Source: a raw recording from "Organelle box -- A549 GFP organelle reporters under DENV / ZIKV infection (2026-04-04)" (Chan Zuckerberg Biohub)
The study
Live human lung adenocarcinoma A549 cells, each well carrying one GFP-tagged organelle marker, were imaged in 3D every 6 hours on a spinning-disk confocal, either uninfected or infected with Dengue or Zika virus. The collection lets organelles be compared over time between these conditions; nobody chose this field for what it shows.

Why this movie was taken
It is one uninfected control field (well B4) of the GOLGA2 line, which has two wells per condition. Left panel: GFP-tagged GOLGA2, a Golgi apparatus marker, as a maximum projection that may not span the cells' whole depth, shown with gamma 0.7; the brightest parts can saturate. Right panel: label-free phase of the same field, one plane, reconstructed from brightfield. Scale 0.352 µm per pixel. There are only 5 frames, at 0, 6, 12, 18 and 24 h after the first frame; filming began a few hours after virus was added to the infected wells. Cells can move, divide or detach unseen between frames. Bleaching, drift and focus were not corrected. The predicted nucleus and membrane channels are not shown.

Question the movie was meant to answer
Without virus, how do the Golgi marker's shape, position and brightness, and the cells' number and appearance, compare across 24 h?

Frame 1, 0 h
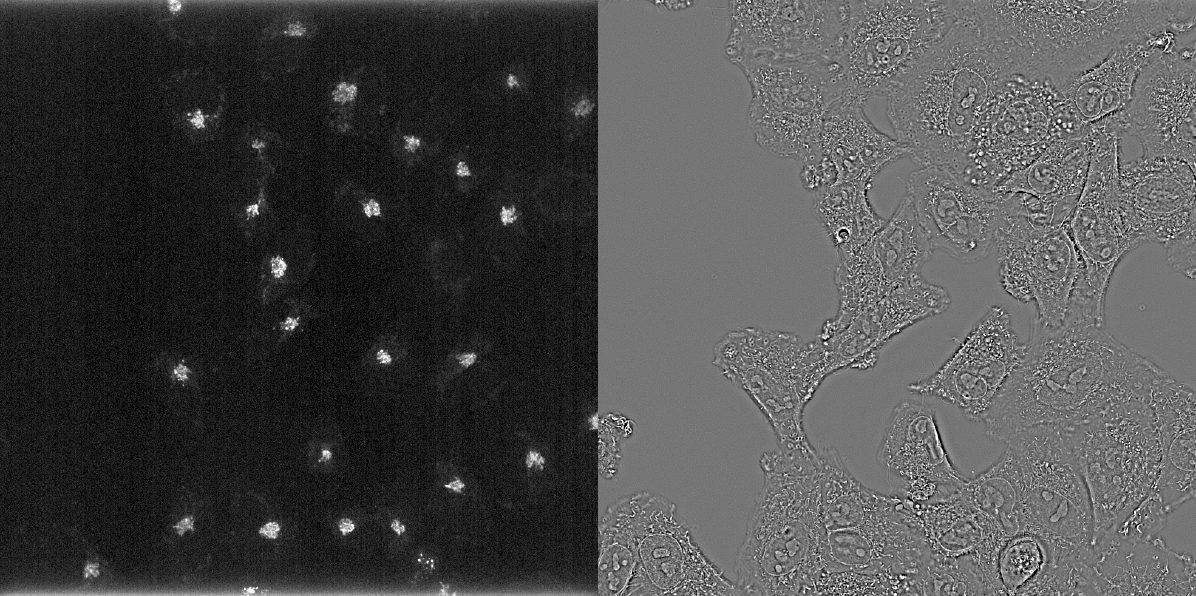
GOLGA2 (GM130) is a matrix protein on the cis face of the Golgi, where cargo arrives from the ER. In other work it helps tether incoming vesicles and link stacks into a ribbon, which dynein gathers near the centrosome along microtubules [PMC8834581]. Its GFP signal therefore reports how the Golgi is organised and positioned. Dengue and Zika replicate on ER membranes and their particles mature through the Golgi, so these uninfected cells set the baseline for Golgi shape, and for cell growth, over 24 h.

The cells are now mostly in interphase with their Golgi assembled. Nearly every marked cell holds one compact, lumpy cluster, typically about 35 µm² in area, beside its nucleus. Faint haze and strands surround some clusters, but similar haze rings nuclei in cells with no bright cluster, so it is not clearly Golgi membrane; it may be cytosolic marker or autofluorescence. Brightness varies between cells, perhaps from uneven expression or Golgi outside the projected depth.

In phase, most cells are flat and spread, with clear nuclei and nucleoli, forming a subconfluent sheet with roughly 30% of the substrate still open to grow or migrate into. One spread cell in the upper sheet is already packed with refractile granules, possibly lipid droplets or vacuoles, while clusters near it stay compact. One cell near the bottom has rounded up, and at its position GOLGA2 is split into separate dots. That fits mitosis, when the Golgi is normally disassembled for partition, though a single frame cannot exclude a stressed or dying cell.

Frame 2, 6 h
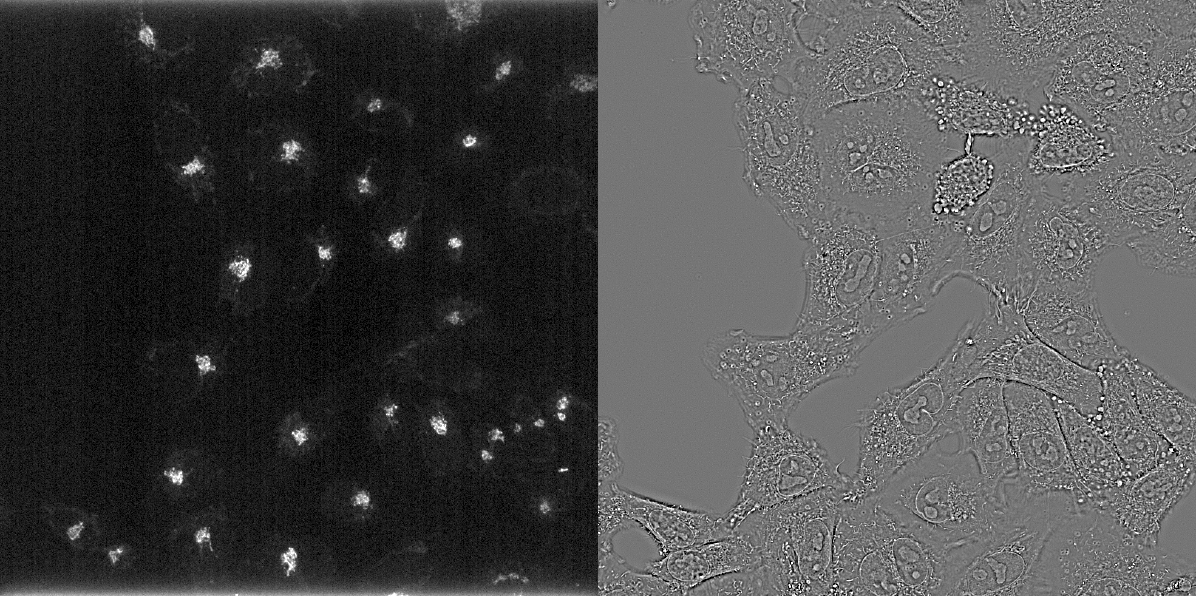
The uninfected cells keep their Golgi assembled while the sheet rearranges. Most GOLGA2 clusters are still compact and beside the nucleus, though most cells have shifted too far to match one by one. A faint strand lies in the granular front of a cell bordering the gap, detached from any bright cluster. It is no brighter than the haze around nuclei without a cluster, so it need not be Golgi tubules or carriers.

The rounded cell near the bottom is gone, and spread cells occupy its area. That fits completed mitosis, but detachment or migration unseen in 6 h is possible.

At the right, where broad, flat cells lay at 0 h, GOLGA2 forms several small separate clumps among closely packed, narrow cells. These may be daughters whose Golgi has not yet coalesced, since in other work mitotic Golgi clusters rebuild into a ribbon gradually from telophase [PMC10941482]; partly fragmented ribbons are the alternative.

Three contracted cells full of refractile granules now lie in the upper sheet, two of them joined by a thin strand. They are where a spread, equally granular cell lay at 0 h, so for at least one of them the granules probably came before the contraction. Each keeps a compact Golgi, so retraction or stress seems likelier than late-stage death; the strand could be a retraction fibre or a leftover link from division.

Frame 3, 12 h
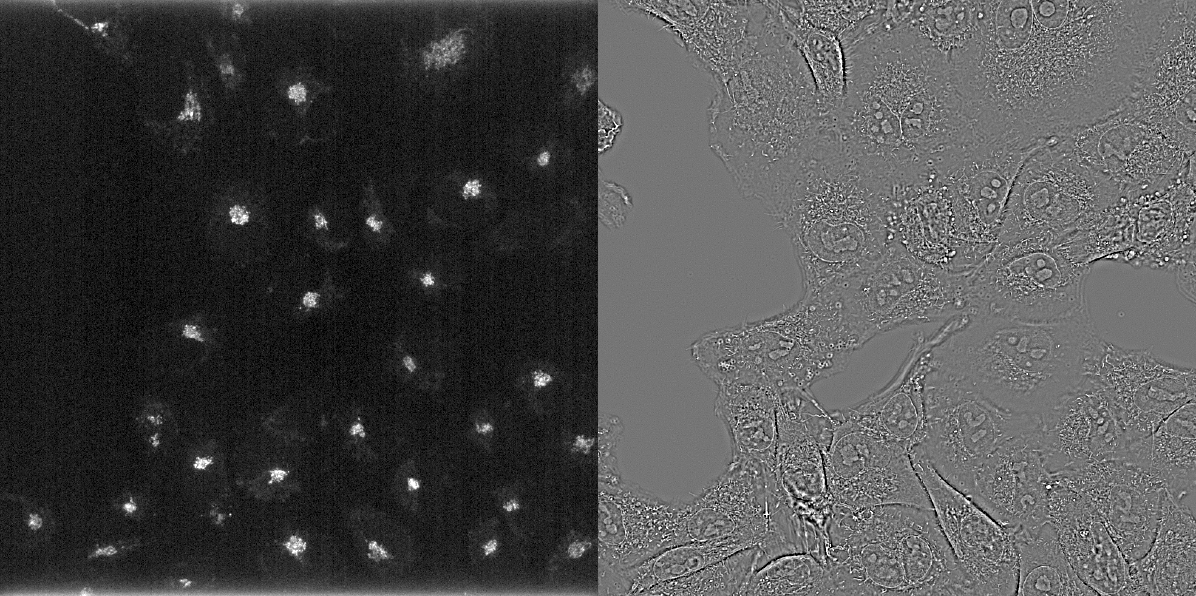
The uninfected cells keep compact, juxtanuclear Golgi while the sheet spreads: the inlet in its middle has shrunk to a small lens-shaped hole, probably through migration and spreading, although the large open area to the left remains. A cell bordering that area at the upper left has a thin line of GOLGA2 signal running from its cluster along its free edge.

The several small GOLGA2 clumps at the right are no longer seen, and cells there now carry mostly single clusters. That fits Golgi fragments merging, but cell turnover or movement could also explain it.

The three contracted, granular cells are also gone from their positions, while flatter granule-rich cells lie nearby. If these are the same cells, they have respread, which favours reversible retraction over death.

Golgi form still varies. A very large cell at the top, with two nuclei, has a broad, loosely packed Golgi of about 130 µm², some four times the typical area; part of it was already in view at 6 h. A neighbour with two closely pressed nuclei, however, keeps a compact Golgi of about 55 µm², as it did at 6 h. Having two nuclei is therefore not enough to loosen the Golgi, and cell size may matter more. Near the lower left, one cell's GOLGA2 is split into two clumps, and a wrinkled, contracted neighbour below it has only faint dots, suggesting stress or partial dispersal. No clear mitosis is caught.

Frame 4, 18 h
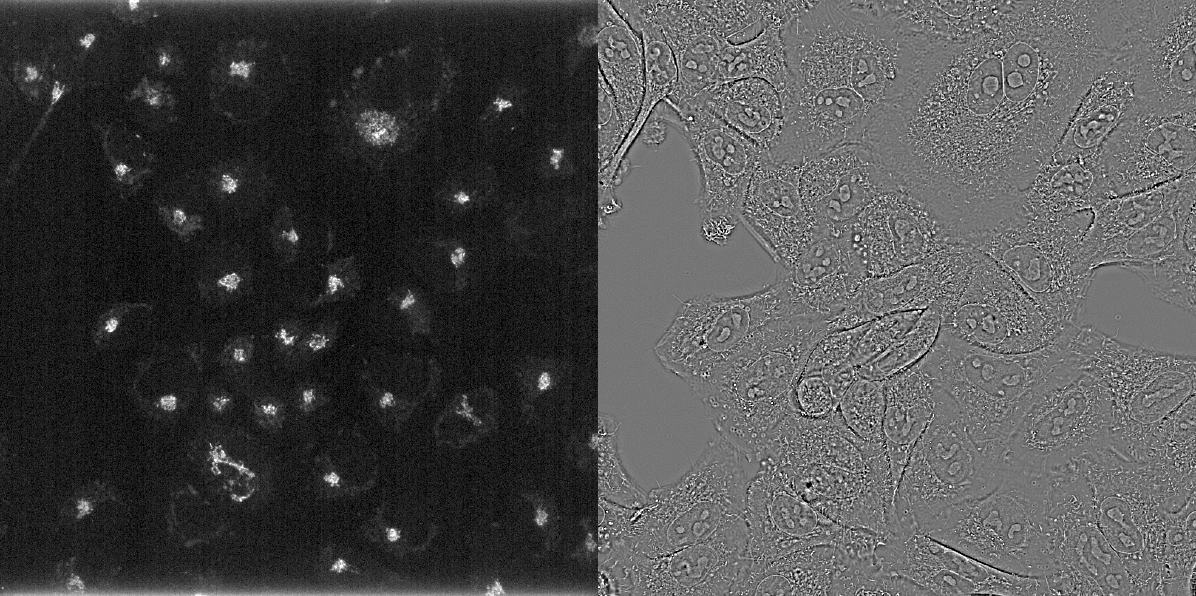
The uninfected cells have closed the small central hole and are now crowding there: a knot of narrow, overlapping cells, one still rounded, fills it. About six small GOLGA2 clusters, each compact, lie in and around this knot, where few were seen at 12 h. Recent divisions with Golgi already rebuilt in the daughters would explain this, though inward migration could contribute. Clusters across the field also look somewhat more numerous, consistent with net growth. Cells have entered the upper left, one extending a thin GOLGA2-positive process along the remaining gap.

The large cell with two nuclei has moved inward; its Golgi is still oversized but rounder, with a denser core. That suggests its loose packing is a stable, gathered form rather than progressive dispersal.

Below the knot, near where the wrinkled cell lay at 12 h, one granular cell's GOLGA2 is stretched into a curving ribbon about 45 µm long along its path, and another cell nearby has a thin, branched one. The long ribbon carries nearly four times the GOLGA2 signal of a typical cluster, so it is not simply an ordinary compact Golgi unfolded: this cell probably has more Golgi, or more marker. Both ribbons look connected rather than scattered, so Golgi shape varies widely even without virus.

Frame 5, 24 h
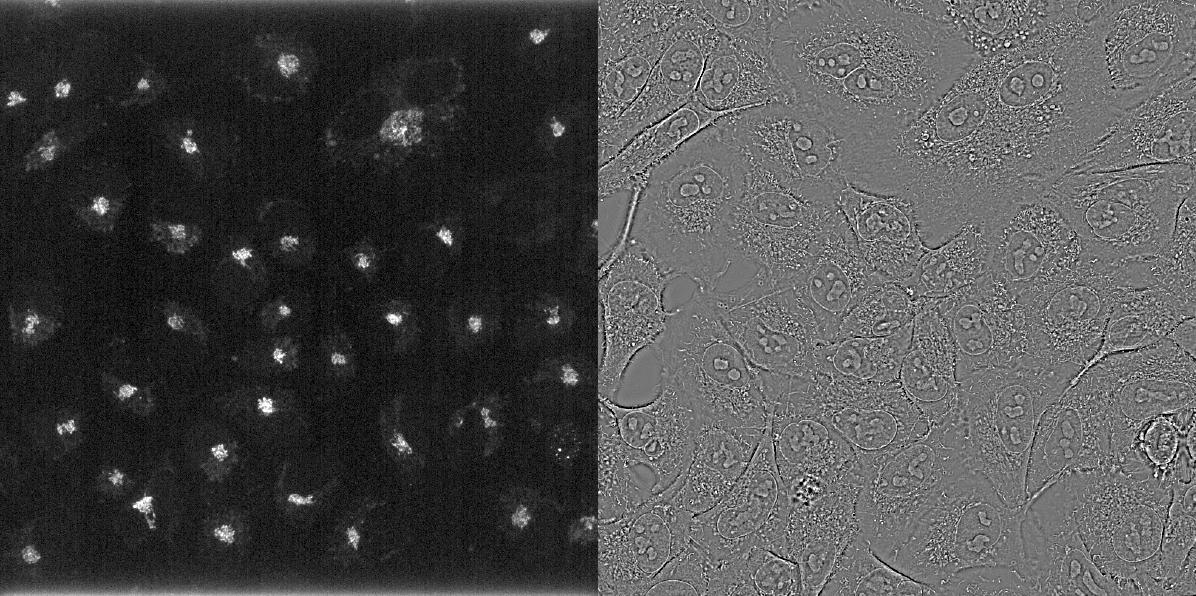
The uninfected cells have nearly completed their sheet: the large left opening is reduced to small gaps near the edge, and the gap at the right has closed. The central knot has relaxed into flat cells, each with a compact juxtanuclear Golgi, so its crowding was transient. GOLGA2 clusters are only slightly more numerous than at 18 h, so spreading and migration probably did much of the closing.

At the right, a cell has rounded up, and its GOLGA2 is now a scatter of mostly faint dots through the cell. A straight dark bar crosses its middle, resembling chromosomes lined up at metaphase. Together these make mitotic Golgi disassembly the likely reading, more firmly than for the rounded cell at 0 h.

The long curved ribbon is gone. Cells at that site now hold compact clusters, and a small mass of dark granules lies between two of them. Each of these two clusters carries less than half the ribbon's GOLGA2 signal, so simple regathering of the ribbon fits poorly; division of that cell, or its moving away, would fit as well.

The large cell's two nuclei have moved apart, with its Golgi beside and between them. The Golgi keeps the rounded outline and roughly the area it had at 18 h, about 155 to 165 µm², with a more uneven interior, so it stays gathered. Across 24 h, GOLGA2 shows no field-wide dispersal or dimming, but individual Golgi vary considerably.

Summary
GOLGA2 marks the cis-Golgi, which in other work is built from linked stacks that dynein gathers near the centrosome. In these uninfected cells the Golgi stayed mostly compact and juxtanuclear for 24 h while the cells formed a nearly complete sheet, open substrate falling from roughly 30% of the field to about 1%. At 0 h one rounded cell had GOLGA2 in separate dots and one spread cell was already full of granules. By 6 h spread cells occupied the rounded cell's site, several small clumps lay among narrow cells at the right, and three granular cells stood contracted near the earlier granular one. At 12 h the inlet had shrunk to a small hole and those contracted forms were gone. By 18 h the hole had closed under a crowded knot of narrow cells with small, compact Golgi, and one granular cell nearby held a long, curved ribbon. By 24 h the knot had flattened, the ribbon was gone, and a rounded cell had dispersed dots around a bar resembling a metaphase plate. That cell is probably in mitosis and the 0 h one may be, but no separation into daughters was caught. Migration, spreading and probably division closed the sheet.

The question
Largely answered for this field. Golgi shape and position are clear in all five frames: most cells keep one compact cluster beside the nucleus, about 35 µm² throughout, with exceptions that are scattered (dots at 0 and 24 h, several clumps at 6 h), stretched (ribbons at 18 h) or oversized (the large cell). Median signal per cluster, with the display gamma undone, changes little and shows no steady fall, although it drops by about a third in two other uninfected fields; saturation, bleaching and focus therefore limit any reading of brightness. Clusters rise from about 27 to 43, consistent with net growth, though migration contributes and clusters are not exact cell counts. Cells stay mostly flat and healthy-looking. In one Zika-infected field from the same experiment many Golgi look looser and scattered at 24 h, so the marker can show dispersal when it occurs, but one field of each cannot establish how infection differs.

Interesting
1. The large cell with two nuclei has an oversized Golgi, about 130 to 165 µm² from 12 to 24 h, becoming rounder by 18 h and staying so while its nuclei move apart. A second cell with two nuclei keeps a compact Golgi of 50 to 60 µm² from 6 to 24 h, and in another uninfected field a very large cell in which only one nucleus is evident also has a big Golgi. Golgi size may follow cell size more than nuclear number. The form is clear, the cause a guess. Test: measure cell area, DNA and centrosomes together, and induce cytokinesis failure.

2. One granular cell's GOLGA2 forms a 45 µm ribbon at 18 h carrying nearly four times the typical cluster signal; at 24 h two clusters beside that site each carry less than half of the ribbon's signal. The cell may have divided or left rather than regathered its ribbon. Stretched ribbons also occur in another uninfected field, so they should not be scored as viral effects. Confidence in the form is high, in its fate low. Test: image every few minutes with microtubule and DNA labels.

3. Three granule-filled cells are contracted at 6 h, yet their Golgi stay clustered; a spread granular cell lies at that site at 0 h and flatter granule-rich cells nearby at 12 h. Granules seem to precede contraction, which could be reversible stress or retraction. Confidence is low. Test: track single cells with lipid-droplet, lysosome and death dyes.

